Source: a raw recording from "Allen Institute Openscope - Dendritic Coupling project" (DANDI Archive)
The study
The authors image distal apical dendrites and cell bodies of pyramidal neurons together in visual cortex of awake mice, to test whether dendrite-soma coupling depends on how well visual input matches predictions. Mice were habituated to Gabor sequences and natural movies, whose patterns were violated in later sessions.

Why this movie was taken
It is one excerpt of many sessions, not chosen for its content. Head-fixed male mouse 660986 (Rbp4-Cre;Camk2a-tTA;Ai93, 91 days), free to run, area LM. Layer 5 pyramidal neurons express GCaMP6f (brighter when calcium rises). Two-photon planes recorded simultaneously: left, nominal 25 µm, aimed at apical dendrites; right, 370 µm, aimed at cell bodies. Bright cells can ghost at the same spot in the other panel. Contrast is fixed but separate per panel. Motion-corrected and denoised; 3 raw frames (11.2 Hz) averaged, about 0.27 s per frame, 42.55 s total. Scale not recorded; orientation may be rotated or mirrored. Movies: 'Touch of Evil' reversed then forward 0.8-9.8 s, forward 10.8-19.8 s; 'worms' reversed 20.8-29.8 s; 'flower' reversed 30.8-39.8 s, reversed then forward from 40.8 s; blank between. Running mostly 36-52 cm/s until about 27 s, slower (13-15) near 11-13 and 21-25 s, then 0-3.

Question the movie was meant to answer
How does calcium activity in each plane vary over time, and does it relate to the movies, running or the other plane?

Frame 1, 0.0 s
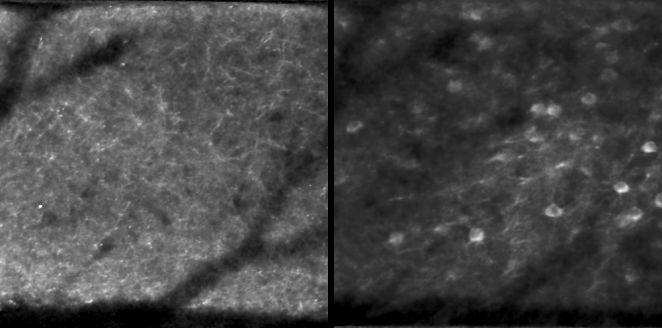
The system is a population of layer 5 pyramidal neurons in area LM, a higher visual area. Each cell body sends an apical dendrite up to layer 1, where its tuft branches. From other work, feedforward input arrives mostly on dendrites nearer the soma, while the tuft receives much of the feedback from higher areas. Spikes that back-propagate up the trunk and calcium spikes generated in the tuft can couple the two compartments. GCaMP6f reports the calcium that enters during either event, so the experiment asks whether tuft and soma signals rise together, and whether that depends on how predictable the movies are.

In the superficial plane, the tufts form a dense mesh of thin, often beaded processes, interrupted by dark surface vessels that absorb light and carry no indicator. In the deep plane, about twenty somata stand out, several as rings because GCaMP is largely excluded from the nucleus, among obliquely cut dendrites. Filled nuclei would hint at overexpression or poor health, and the clearest cells here do not show them.

The mouse is running before a blank screen. A few somata are brighter than their neighbours, but one frame cannot separate activity from higher expression or better focus; changes over time must decide.

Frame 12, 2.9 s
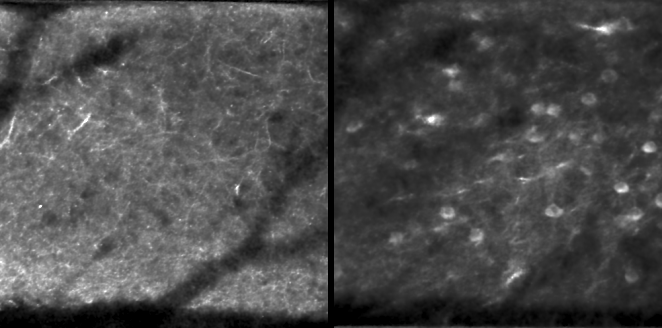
Individual neurons are now firing in brief, sparse bursts, while most resolved somata hold steady. A deep dendrite brightens at about 1.6 s, and by 2.9 s a soma that was almost invisible shows a clear ring, with several other deep cells or thick processes also bright. These had low resting fluorescence, so the rise is probably calcium entering during spikes. Most somata bright at the start have barely changed, which points to expression or resting level rather than activity.

In the tuft plane, a few isolated branches brighten by 1.9 s and largely fade by 2.4 s; different branches are lit at 2.7-2.9 s, in step with one thick deep process. They could be local dendritic spikes, or the in-focus pieces of tufts invaded by spikes from below. Without traced trunks this does not show coupling.

The resolved cells do not respond together when the movie begins at 0.8 s, but the diffuse fluorescence between them does change. In both planes it is lowest near 1 s, starts rising about half a second after onset and gains more than 10% by 2.9 s. In other visual cortex work, such neuropil signal sums many fine processes and responds to visual stimuli more reliably than single cells [PMC5519560]. With under a second of blank and the mouse running fast, one onset cannot credit the movie.

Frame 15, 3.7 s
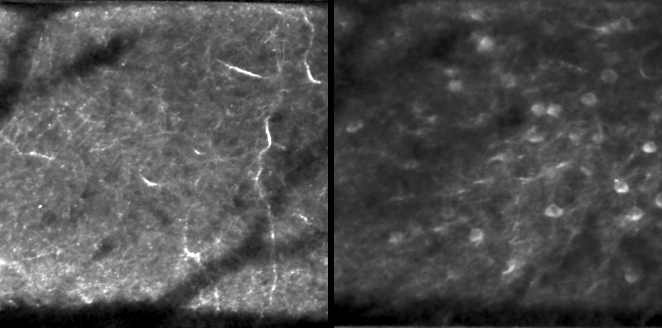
Calcium has now flooded long stretches of several tuft branches while the bright events in the deep plane mostly quiet. Three branches that were faint at 2.9 s brighten together by 3.2 s. One of them can be followed across more than half the field, passing beneath a vessel, and it remains bright at 3.7 s. Other branches join by 3.5 s. Such extended signal favours regenerative spikes spreading through the dendrite over calcium confined to single synapses. Because it outlasts one or two frames, calcium probably kept entering, through a tuft plateau or repeated back-propagating spikes. Whether these branches share one neuron is unknown.

Below, the ring-shaped soma fades sharply by 3.2 s, as expected of GCaMP6f after a short burst. A dendrite peaks at 3.2 s and fades, while another soma and a thick process brighten at 3.7 s. The resolved events therefore diverge between planes, but the parent somata of these tufts may lie outside the imaged plane, so this does not demonstrate uncoupling. The diffuse signal does not diverge: it keeps climbing in both planes to a shared peak near 3.7 s, so the fine processes at both depths are becoming more active together. Running stays fast; the changing movie images could contribute, but nothing here tests that.

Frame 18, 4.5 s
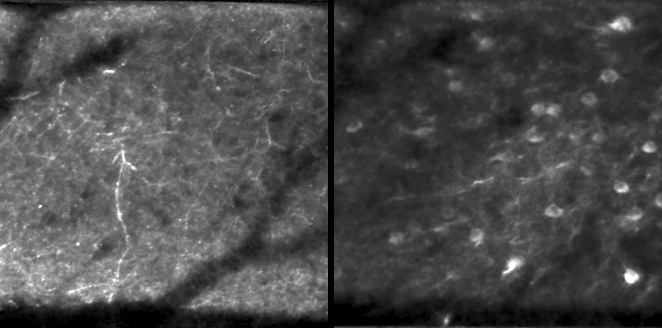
Activity has passed to a different set of neurons in both planes, as expected if these cells fire sparse bursts at separate times. In the tuft plane, most branches lit at 3.7 s dim by 4.0 s; the long one fades last, leaving mainly its upper segment by 4.3 s. Calcium entry has therefore probably stopped there, and clearance now dominates.

A new tuft dendrite appears faintly at 4.3 s and is bright at 4.5 s along a long stem and the short branches at its fork. Signal continuous across the branch point suggests a regenerative event shared by connected branches, but 0.27 s frames cannot show where it began.

Below, the thick process noted at 3.7 s brightens strongly by 4.0 s and now looks like a soma with a proximal dendrite. A second soma jumps to near its peak at 4.3 s and two more are bright at 4.5 s, while many neighbours stay steady. One of those two starts faintly at 4.3 s and peaks at 4.5 s, matching the forked tuft frame by frame, so it is the better coupling candidate; the second soma leads the tuft's peak by a frame. With several cells active, chance remains plausible.

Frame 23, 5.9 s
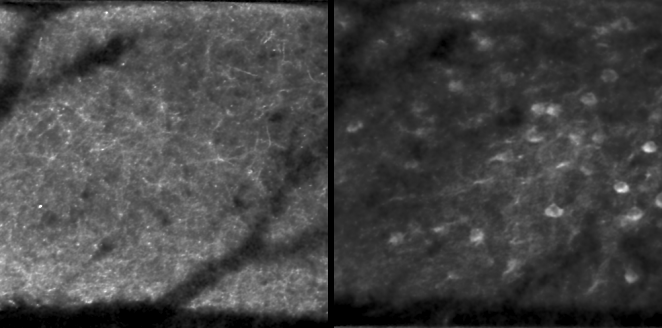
The neurons that fired near 4.5 s are now clearing calcium. The forked dendrite is faint by 4.8 s and gone by 5.1 s, and the soma that peaked with it falls to about 60% of its rise at 4.8 s and 20% at 5.1 s. The soma that led by a frame is slower and still dimming at 5.9 s. Slower somatic decay is known from layer 5 cells in primary visual cortex [PMC6974354], and a thin branch's high surface-to-volume ratio probably speeds extrusion, though that slow soma may simply have fired more spikes. The shared decline keeps the better-matched soma-tuft pair possible, but it is still one untraced event.

New bursts are equally brief. At 4.8 s three separated tuft segments that first lit at 1.9 s light again together, which suggests that they belong to one neuron or a repeating group; two deep cells brighten too, then dim. A deep soma or thick process begins rising at 5.1 s and peaks at 5.4 s, when a cluster of tuft branches, dark one frame earlier, lights up and then vanishes by 5.9 s. Deep-first order would suit back-propagation within one cell, but another tuft branch shares the deep timing more closely and neither is traced to it.

By 5.9 s both planes are quiet while the movie and fast running continue, so neither by itself keeps the population firing.

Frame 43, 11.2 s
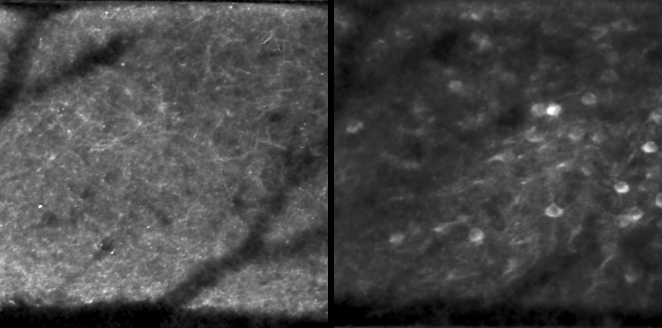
The population stays sparsely active, but around 9.4 s one deep cell produces the strongest somatic calcium signal so far. Between 8.6 and 9.4 s, a deep soma at the edge of the field brightens enough to reveal its proximal dendrites, probably through a high-frequency burst. Several tuft segments are also intensely lit, though over less of the field than at 3.5 s; some lie roughly in line and may be one dendrite weaving through the plane. By 10.4 s those tuft segments are dark while the soma is only dimmer, again fitting faster clearance in thin branches. Their overlap makes a coupling candidate, but no trunk connects them; the faint patch above the soma in the tuft plane is probably its ghost.

At 9.9-10.2 s, in the blank, the separated tuft segments seen at 1.9 and 4.8 s light together a third time, which strengthens the case for one neuron or a repeating group and shows that ongoing movie input is not required. A deep dendrite peaks at 10.4 s, but it was not active with them before. Meanwhile the diffuse signal of both planes falls through the blank by roughly 7-8%, reaching its low near 11 s.

At 11.2 s one of two adjoining somata brightens while the tufts are quiet. The forward movie has just begun and running is slowing, so one cell's rise cannot be assigned to either.

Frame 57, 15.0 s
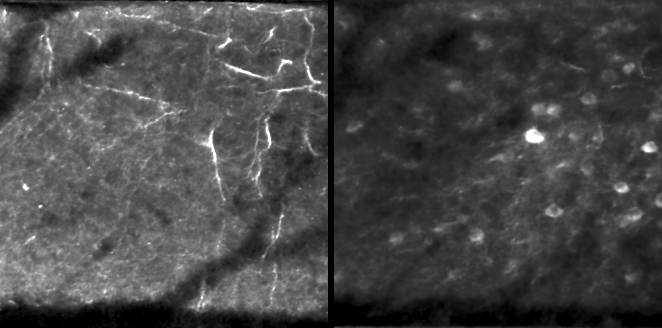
The neurons first answer the new movie's opening seconds with a shared rise, then the tuft plane moves to its most widespread calcium entry so far. Diffuse fluorescence in both planes starts rising about 0.4 s after the 10.8 s onset, gains about 10% and peaks near 11.8 s, while running is slow, so speeding up does not explain it. It resembles the rise after the first onset, and a visual response is a fair suspicion. At 11.8-12.3 s a forked tuft pair and long branches on the far side of the field are bright, and one soma saturates at 12.0 s, revealing its proximal dendrites, a coupling candidate. The forked pair lasts until about 13.1 s, longer than the other branches.

An edge soma is intense at 13.4-13.6 s while the tufts are dark. By 14.5 s many branches across the field are bright, and by 15.0 s a long one has gone dark while others newly light, so at least two events overlap, probably in different neurons. The extended signal again suggests regenerative spikes. Some of the lit branches are those of 3.2-3.7 s, which suggests that the same tuft fires again. Another soma becomes intense by 15.0 s, but it was at rest at 3.2-3.7 s, so it is a poor match for those branches. Faint thin lines in the deep plane match bright tuft branches and are probably ghosts.

This spread follows renewed speeding up, so arousal or feedback could contribute. The movie is also advancing, so one episode cannot separate these.

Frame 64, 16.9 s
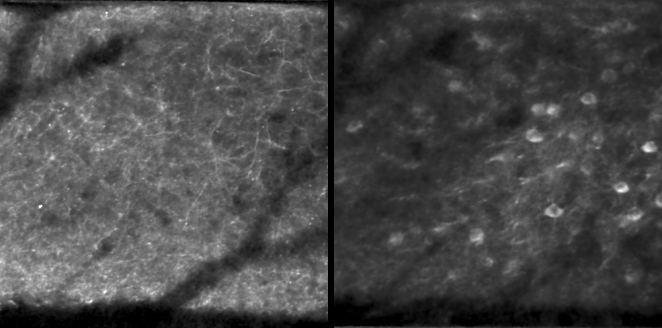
The widespread tuft event ends within about half a second of its peak, and calcium clearance takes over. It ends in two steps: the long branches that led at 14.5 s were already dark by 15.0 s, whereas the rest dim together at 15.3 s, are only faint traces at 15.5 s and are close to resting by 16.1 s. This staggering, together with the later group's inclusion of branches that fired without the long leading one at 3.2-3.7 s, favours at least two neurons or co-active groups. Within the later group, the shared decline suggests that calcium entry stopped at nearly the same time.

Below, the intense soma stays bright through 15.5 s and falls sharply by 16.1 s. It could partner some branches that lit only at 15.0 s, since slower clearance in its larger volume could explain the lag, but longer firing or display saturation could too. The faint thin lines in the deep plane vanish with the tufts, supporting their reading as ghosts.

One other soma rises modestly around 16.1-16.3 s and fades by 16.9 s without a matching tuft event. Both planes quiet while the movie and fast running continue, so running fast is not sufficient to sustain widespread tuft activity.

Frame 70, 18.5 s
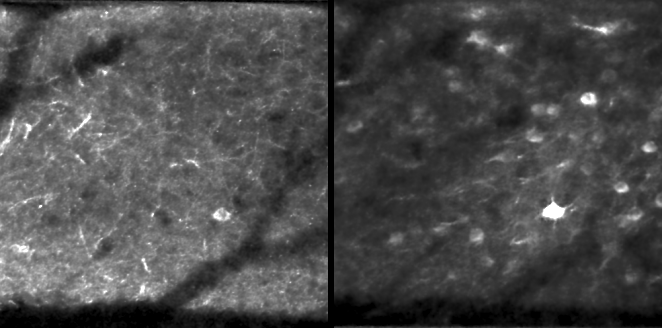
The population has returned to successive bursts, several of them repeats of earlier ones, ending in one very strong somatic event. At 17.1-17.4 s the separated tuft segments of 1.9, 4.8 and 10.2 s light together for the fourth time. One deep soma brightens with them, but no deep cell does so on all four occasions, so the parent probably lies outside the imaged plane. At 17.7 s the tuft cluster of 5.4 s fires again, then fades by 17.9 s; a second deep cell peaks with it. Such fixed groupings are expected of branches sharing one neuron, since tuft transients in layer 5 cells of primary visual cortex are mostly tuft-wide [PMC6974354].

One soma then jumps from a stable resting ring at 17.9 s to display saturation at 18.2 s, revealing its proximal dendrites, probably through a high-frequency burst. Its steady resting brightness therefore did not mean it was silent or unhealthy. Short tuft segments across the field also light up at 18.2 s, some faintly a frame earlier, making another untraced coupling candidate. The ring now in the tuft plane lies directly above this soma and is almost certainly its ghost.

By 18.5 s another soma and several deep processes join in. One of these processes and the tuft branches lit with it are the same as at 2.7-2.9 s, so this pairing has now occurred twice, stronger evidence for coupling than one overlap.

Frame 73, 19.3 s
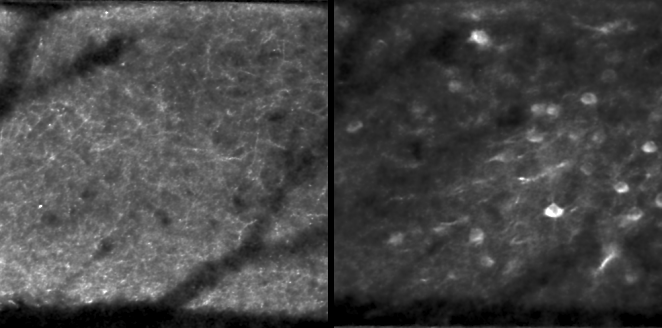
The strongly firing soma and the tuft branches lit with it are now clearing calcium, while firing passes to other cells. The tuft segments dim together by 18.7 s and are almost gone by 19.0 s. The soma still looks saturated at 18.7 s, but its ghost in the tuft plane has already weakened, so its calcium was probably falling too. Some of its apparent lag is therefore a display limit. By 19.3 s its proximal dendrites have faded and the dimmer nucleus is re-emerging, consistent with recovery after a burst. The timing keeps the coupling candidate alive, but it remains untraced.

Another soma peaks at 18.7-19.0 s and is dimming by 19.3 s. One deep dendrite lights along its length at 19.0 s, and another brightens sharply at 19.3 s, probably each from a different neuron. Only a few tuft branches brighten faintly at 19.0 s. Resolved activity thus becomes mainly deep, while the diffuse signal falls steeply in both planes. The movie is still playing and the mouse still running fast, so this fall needs neither a blank nor a stop.

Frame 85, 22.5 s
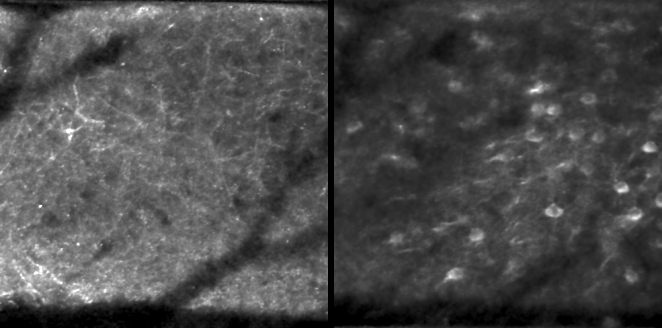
The neurons pass from mainly deep bursts, through a quiet spell, to renewed calcium entry in both planes. At 19.8-20.1 s a deep soma with its thick dendrite, a second soma and a short process are bright while the tufts are quiet; most fade by 20.3 s. One short beaded tuft branch lights at 20.3 s alone, and another deep cell peaks at 20.9 s, without an obvious partner in the other plane.

Few resolved cells or branches fire at 21.4-21.9 s, yet the 'worms' movie, which began at 20.8 s, is followed by a population change. Diffuse fluorescence in both planes, lowest around onset, starts rising about 0.3-0.5 s later and is about 13% higher by 22 s. This is the third onset in a row with such a rise, which supports a visual contribution. The signal dips again in the blank before it, and the rise scales with tissue brightness, unlike stray screen light. By 22.5 s, several deep cells and two groups of tuft branches are active. One group radiates from a compact node, probably where a trunk divides, suggesting a regenerative event across that arbor; the small deep spot below it is probably its ghost. The parent soma remains unidentified.

The mouse is now running slowly, which weakens the earlier idea that speeding up drives tuft activity and means the onset rise does not need faster running.

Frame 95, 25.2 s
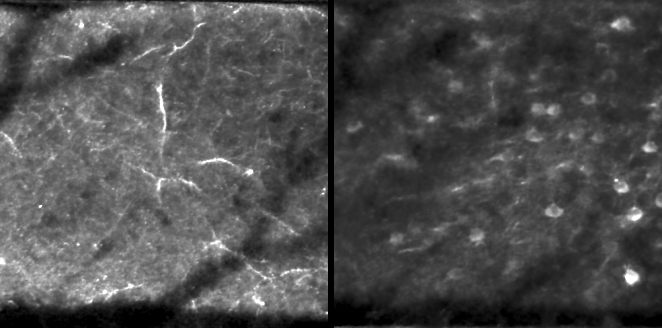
The neurons produce three episodes: a burst shared by cells in both planes, the return of an earlier soma-tuft pairing, then a second widespread tuft event. By 23.0 s the arbor around the node is dark and other tuft branches have lit, alongside several somata; two of these become intense by 23.3 s, probably through high-frequency firing. One is the soma that was intense at 15.0 s, now with different tuft branches, so its earlier pairing was probably coincidental for at least one set. By 23.8 s the tufts are back near rest while those somata are still dimming, again showing slower somatic decay.

At 24.4-24.6 s the forked tuft dendrite of 4.5 s fires again. The soma that tracked it then rises in the same frames and peaks with it at 24.6 s. A repeated match strengthens this coupling candidate. The other soma of 4.3 s now peaks at 25.2 s, after the fork has gone dark, so it led once and lagged once and is less likely to be the parent.

At 25.2 s separate branches across the tuft plane are bright, including the cluster of 5.4 and 17.7 s, suggesting regenerative spikes in more than one tuft. The faint vertical line below the brightest tuft branch is probably its ghost. As at 14.5 s, this spread comes around the end of a slow-running spell, but the 23.0-23.3 s burst came during slow running; two episodes remain weak evidence.

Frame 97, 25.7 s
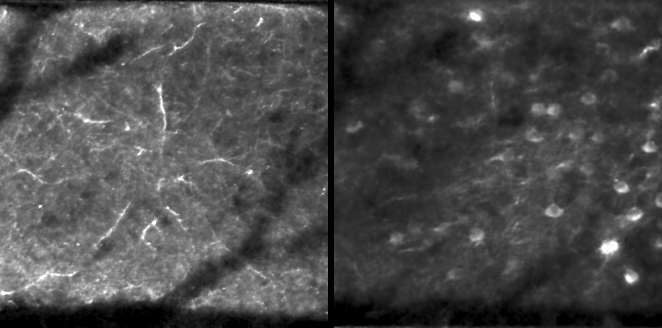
The tuft plane hands activity from one set of branches to another, while two deep somata begin intense firing. The first branches hold or strengthen until 25.4 s, then fade unevenly: those near the lower vessel almost vanish by 25.7 s, while the thicker vertical branch stays visible, perhaps because it clears calcium more slowly. A hooked branch and another short one are already rising at 25.4 s and are joined by several long branches at 25.7 s. This staggered timing favours at least two events, probably in different neurons.

Below, one soma goes from a faint ring to display saturation in a single frame, hiding its dark nucleus, as expected of a high-frequency burst. A second deep cell and a dendrite brighten with it, while the earlier edge soma dims. The somata coincide with the second tuft set, a coupling candidate. Some of these branches seem to lead, but the ring soma may already rise slightly at 25.4 s, so direction is unresolved.

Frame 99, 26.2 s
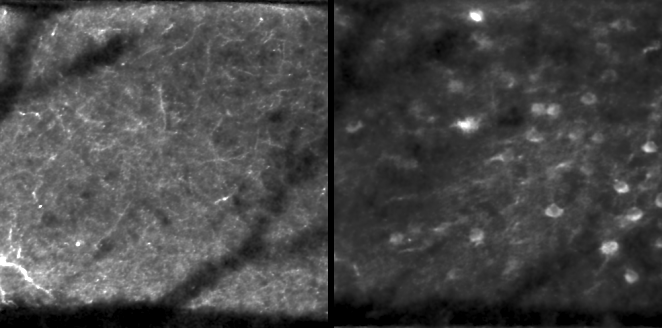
The widespread tuft event ends and calcium entry becomes confined to fewer dendrites. The second set of branches dims together by 26.0 s and is mostly near rest at 26.2 s. The deep line beneath the vertical branch fades with it, supporting its reading as a ghost. Meanwhile, a thick dendrite at the field's edge lights up at 26.0 s and intensifies by 26.2 s across its forks, with short branches brightening nearby. This suggests a regenerative event near a major branch point, perhaps where a trunk enters the tuft.

Below, the ring soma that had saturated is still bright at 26.0 s and dims by 26.2 s, lagging the tufts again. The second deep cell stays near its peak, possibly through longer firing. A third soma rises slightly at 26.0 s and then becomes intense. It overlaps the edge tuft, but they are untraced and laterally far apart, so this is only a weak coupling candidate. Running is still fast, so slowing does not explain the tuft plane's quieting; the changing images of 'worms' could contribute.

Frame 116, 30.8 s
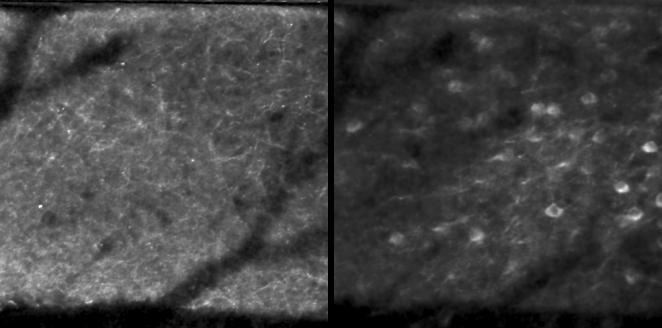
Resolved firing winds down into a sustained quiet around the time the mouse stops running near 27 s. The forked edge tuft is already dark at 27.0 s, while the somata that were intense decline more slowly. The lower one still stands out at 27.0 s and has almost vanished by 28.4 s, so most of its brightness was activity, and it probably kept firing for a time. Two deep spots and one tuft branch brighten at 27.0 s and then fade. At 28.4 s two widely separated tuft branches light up without an obvious deep partner, so dendrites can still fire after the stop. The deep plane is then near rest at 29.2-30.8 s, leaving only somata with steady resting fluorescence, while in the blank, around 30.2 s, small tuft branches beyond the lower vessel light briefly.

The diffuse signal does not follow the stop. It changes little between 26.5 and 30.2 s, with a small bump at 28.4 s, and then falls in both planes during the blank, as in earlier blanks. 'Worms' runs until 29.8 s, so the resolved cells quieted before the blank and the diffuse signal in it. In layer 5 neurons of primary visual cortex, running raises tuft activity [PMC6974354], so stopping could contribute to the first. However, quiet spells also occurred during fast running, and one stop cannot establish cause.

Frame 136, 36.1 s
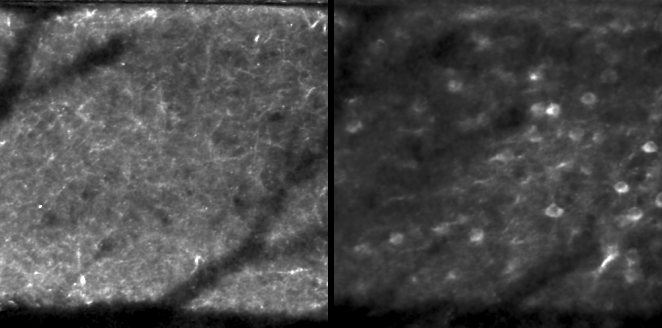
The quiet gives way to sparse firing while the mouse stays almost still, so neither running nor speeding up is required for tuft activity, which weakens the speeding-up idea. The reversed 'flower' movie starts at 30.8 s, and both planes remain near rest at 31.6 s. At 31.8-32.1 s tuft branches beyond the lower vessel and one deep soma then brighten together, and a second deep cell, beside the vessel, peaks at about 32.4 s. The diffuse signal of both planes rises by about 10% to a brief peak at 32.1 s. This fourth onset rise starts later than the others, about 1 s after onset, and is gone by 32.6 s, so it supports a visual contribution only weakly; arousal may have made the earlier ones larger.

At 33.2-33.5 s long tuft branches beyond the lower vessel flood with calcium, probably through a regenerative spike, and are dark by 34.3 s. One other deep cell peaks at 33.2 s, but they are untraced. After a lull at 34.3-35.3 s, separated tuft branches near the field's edges light up at 36.1 s, together with a thick deep process, one of the adjoining somata and a small deep spot. The diffuse signal peaks then too, more than 5 s after onset, so part of it fluctuates without any onset. Several neurons are probably co-active; the shared timing makes a coupling candidate only.

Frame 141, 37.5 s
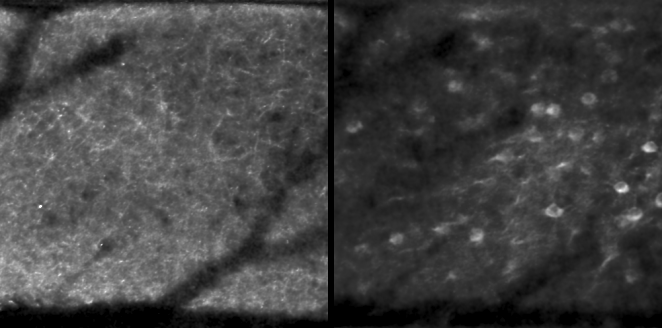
The neurons that fired together at 36.1 s are now clearing calcium, and both planes return to near rest. Tuft branches lead: most dim by 36.4 s, with those near the field's edges lingering, and nearly all are dark by 36.7 s. In the deep plane, the small spot and the brighter of the two adjoining somata also drop sharply by 36.4 s, so not every deep structure lags the tufts.

The thick deep process does: it is still intense at 36.4 s, then fades stepwise to a faint streak by 37.5 s. Its larger volume probably slows clearance, but a few extra spikes around 36.4 s would look the same. The same process also fired at 10.4, 19.5 and 23.3 s, when these tuft branches stayed dark. This weakens its pairing with them, although somatic events in layer 5 cells of primary visual cortex often fade before reaching the tuft [PMC6974354].

One other deep cell brightens modestly, peaks at 36.7 s and fades by about 37.2 s, without a matching tuft event. The diffuse signal of both planes falls with the bright events, so the decline is shared widely. The reversed 'flower' movie continues and the mouse is nearly still, so stopping does not account for the event ending.

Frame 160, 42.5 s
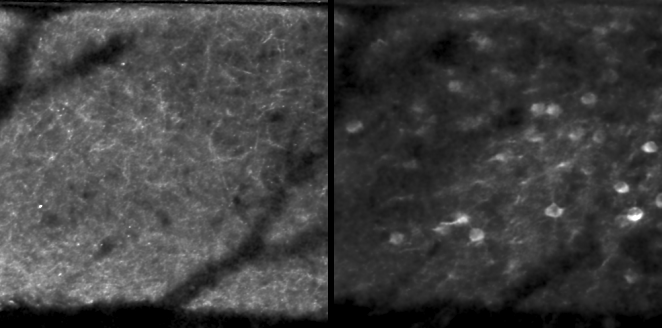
The neurons keep firing in brief bursts while the mouse barely moves, some new and some repeats. At 38.5-38.8 s many tuft branches light beyond the lower vessel and near the field's edges, together with two deep cells and a peak in the diffuse signal of both planes. All fade by about 39.6 s, and the diffuse signal stays low through the blank. At 40.1 s, in the blank, two nearby somata become intense within one frame while the tufts show only faint segments. Both were at rest at 39.9 s, so this firing began after the movie ended; a response to its end is possible.

By 40.9 s those somata are much dimmer, yet the forked tuft pair of 12.0 s and branches beyond the lower vessel are bright. The soma that saturated with that pair at 12.0 s now stays at rest, so it is probably not the parent. The pair's first faint signal falls in the frame that spans the movie's restart, leaving little time for a visual response.

The diffuse signal rises again about 0.4 s after the restart and peaks near 41.9 s. At 41.7 s the soma that fired at 20.1 s fills with calcium along its thick dendrite, an edge soma brightens, and other tuft branches light. By 42.5 s the tufts are dark while both somata remain elevated, again fitting faster clearance in thin branches. Diffuse activity is thus shared between planes and tends to follow movie onsets, but without traced trunks coupling of particular cells is not established.

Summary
Layer 5 pyramidal neurons take in input through a deep soma and basal dendrites and a distant apical tuft; spikes travelling up the trunk, or calcium spikes in the tuft, can link them. Here GCaMP6f shows two layers of activity. Resolved cells and branches fire brief, sparse bursts over steadily fluorescent somata, and several tuft groups fire repeatedly: one at 1.9, 4.8, 10.2 and 17.1 s, others at 5.4, 17.7 and 25.2 s, 4.5 and 24.6 s, 2.7 and 18.5 s, and 12.0 and 40.9 s. Tuft calcium is most widespread at 14.5-15.0 and 25.2-25.7 s, with smaller peaks near 3.5, 12.0, 18.5 and 23.3 s. One soma saturates at 12.0 s and another jumps from a resting ring at 18.2 s. Beneath these events, diffuse fluorescence rises and falls together in both planes, dipping around the blanks. Resolved firing quiets as running stops near 27 s, then resumes at 31.8-32.1, 33.5, 36.1, 38.5-38.8 and 40.1-41.7 s. By 42.5 s the tufts are quiet while two somata remain elevated.

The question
The movie answers the question partly. The planes vary together: their diffuse signals correlate at 0.94, and the amount of bright activity at 0.63, at zero lag. Individual bursts still diverge, with deep cells alone at 19.3 and 42.5 s. Ghosting is far too weak to explain the shared diffuse signal, though out-of-focus light could add to it. Diffuse signal rises after every movie onset, 0.3-0.5 s later except at 30.8 s (about 1 s), by about 9-14% at the first three. The fourth rise is brief and late, in a still mouse. The rises are not stray screen light, since they scale with tissue brightness, and the same mouse shows one at a blank-to-Gabor onset; a session without running shows them less consistently. Similar peaks near 36 and 38.8 s had no onset. Before 27 s bright activity covers about four times more of the tuft plane and more than twice as much of the deep plane as after, but tufts also fire while the mouse is still, and the movies differ, so running's share is not isolated.

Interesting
Tuft groups reused the same branches. Two kept a deep partner: the fork of 4.5 and 24.6 s with one soma, and the branches of 2.7 and 18.5 s with one thick process. The group that fired four times had no consistent partner, so its soma probably lies outside the plane; in primary visual cortex almost all tuft events accompany somatic ones [PMC6974354]. I am confident of the repeats, less of the pairs. Tracing trunks in a volume stack would test them.

The onset response was clearest in the diffuse signal, not in resolved cells. Many small responses in fine processes, including tuft branches receiving feedback, could sum there. I am fairly confident of the timing, not its source. Repeating each movie many times while silencing layer 1 feedback, sorted by running, would test it.

Resting brightness poorly predicted firing, and tufts often dimmed before somata (15.5, 23.8, 42.5 s), though some deep structures dropped just as fast (36.4 s). Faster clearance in thin branches is likely, but longer somatic firing and saturation could mimic it. Known spike trains evoked in single filled cells, imaged unsaturated at both depths, would separate these.

